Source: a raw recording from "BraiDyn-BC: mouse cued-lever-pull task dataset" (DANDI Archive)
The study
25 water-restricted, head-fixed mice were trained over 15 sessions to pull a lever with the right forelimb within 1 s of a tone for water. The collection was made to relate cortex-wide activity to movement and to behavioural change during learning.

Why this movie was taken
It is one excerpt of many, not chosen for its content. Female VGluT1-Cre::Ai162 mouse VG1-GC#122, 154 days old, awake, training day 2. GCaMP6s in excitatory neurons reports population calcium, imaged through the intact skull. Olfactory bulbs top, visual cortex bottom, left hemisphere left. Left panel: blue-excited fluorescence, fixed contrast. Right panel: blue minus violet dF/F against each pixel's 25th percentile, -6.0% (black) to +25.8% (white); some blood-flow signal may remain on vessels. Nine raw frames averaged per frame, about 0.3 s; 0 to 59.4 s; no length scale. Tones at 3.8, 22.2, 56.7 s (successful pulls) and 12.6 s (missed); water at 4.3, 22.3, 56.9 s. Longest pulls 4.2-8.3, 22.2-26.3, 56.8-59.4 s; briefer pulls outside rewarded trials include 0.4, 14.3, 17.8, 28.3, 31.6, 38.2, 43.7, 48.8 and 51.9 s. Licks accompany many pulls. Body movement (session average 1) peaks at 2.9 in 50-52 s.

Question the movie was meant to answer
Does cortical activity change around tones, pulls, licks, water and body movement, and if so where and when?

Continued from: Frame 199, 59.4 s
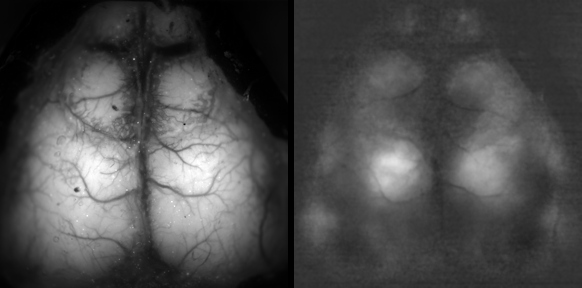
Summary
The dorsal cortex of this awake mouse alternates between low activity and bilateral bursts in which linked excitatory populations are recruited in a loose sequence. Frontal motor and far-lateral, probably orofacial and whisker, cortex often rise first (0.3, 18.0, 38.4, 40.5 s). The paired medial patches, probably hindlimb and trunk somatosensory cortex, join with or just after them and outlast them (41.4-42.0 s), perhaps through postural feedback. The first two rewarded trials recruit most dorsal cortex (4.8, 22.8 s); the third recruits sensorimotor cortex but little left visual cortex (57.6 s). As each long pull continues, activity concentrates in the medial patches (6.0-8.7, 24.6, 59.1 s), as it also does during vigorous movement (51.6 s).

Between bouts, sensorimotor cortex often falls to its lowest values (21.3, 37.5, 42.6 s), probably through withdrawn excitatory drive. Visual cortex often follows its own course: it stays active through the 21.3 and 40.2 s dips, reverses at 30.9 s before a pull, and rises before the 12.6 and 56.7 s tones. The olfactory bulbs rise roughly a second after sensorimotor bursts, perhaps with sniffing.

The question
The movie answers this partly. Activity clearly changes around pulls, licks and body movement. Medial somatosensory activity tracks the load sensor most closely (rank correlation about 0.9 over 2 s periods; frontal 0.7, visual 0.2-0.3), and this holds after allowing for pull and lick time. Brief pulls vary, from modest (14.7-15.3 s) to very strong (40.8 s).

Tone, pull and water fall within about 0.5 s on rewarded trials, so their effects cannot be separated. The missed tone brings no visible rise from 12.6 to 13.5 s. Licking usually accompanies frontal and far-lateral onsets, even without a pull (11.5 s) or before one (34.7 s), but these zones then fade while licking continues (4.8-6.6, 23.4-24.9, 57.6-59.4 s). The licking-free pull at 51.9 s gives a left-biased response, as right-forelimb drive predicts; one case proves little. Strong bursts need neither tone nor water. One session says nothing about learning.

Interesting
1. Sensorimotor dips often precede recruitment (21.3, 37.5, 42.6 s), and the lowest periods fall when the mouse is stillest. They could mark loss of movement-related drive, inhibition or a synchronous down-state. I am confident they recur, but they also follow earlier bursts by about two seconds, and the baseline is each area's own lowest quartile, so they need not be active suppression. Uncorrected fluorescence falls as well at 21.3, 37.5 and 42.6 s, but hardly in the medial patches at 3.6 and 55.8 s, where the blood-flow subtraction makes most of the dip. Electrophysiology with separate haemodynamic signals would test this.

2. The medial patches are bilateral despite a right-forelimb task, lie where hindlimb cortex is expected (mapped elsewhere just behind bregma and medial to forelimb cortex, PMC10097678), and outlast a brief pull at 41.4 s. Bracing feedback is plausible (moderate to high confidence). The left becomes stronger about a second into all three long pulls, though the right exceeds it at 8.7 s, so right-limb input may add. Somatotopic mapping, paw-force sensors and altered body support would test this.

3. The olfactory bulbs follow sensorimotor bursts by about 0.6-0.9 s, with or without water, including after the 40.8 s burst (peak 42.0 s). Sniffing could explain this, since bulb neurons lock to airflow (PMC7378796), but the delay could also reflect blood flow or tissue movement (low to moderate confidence). Respiration recordings with odour control would test it.

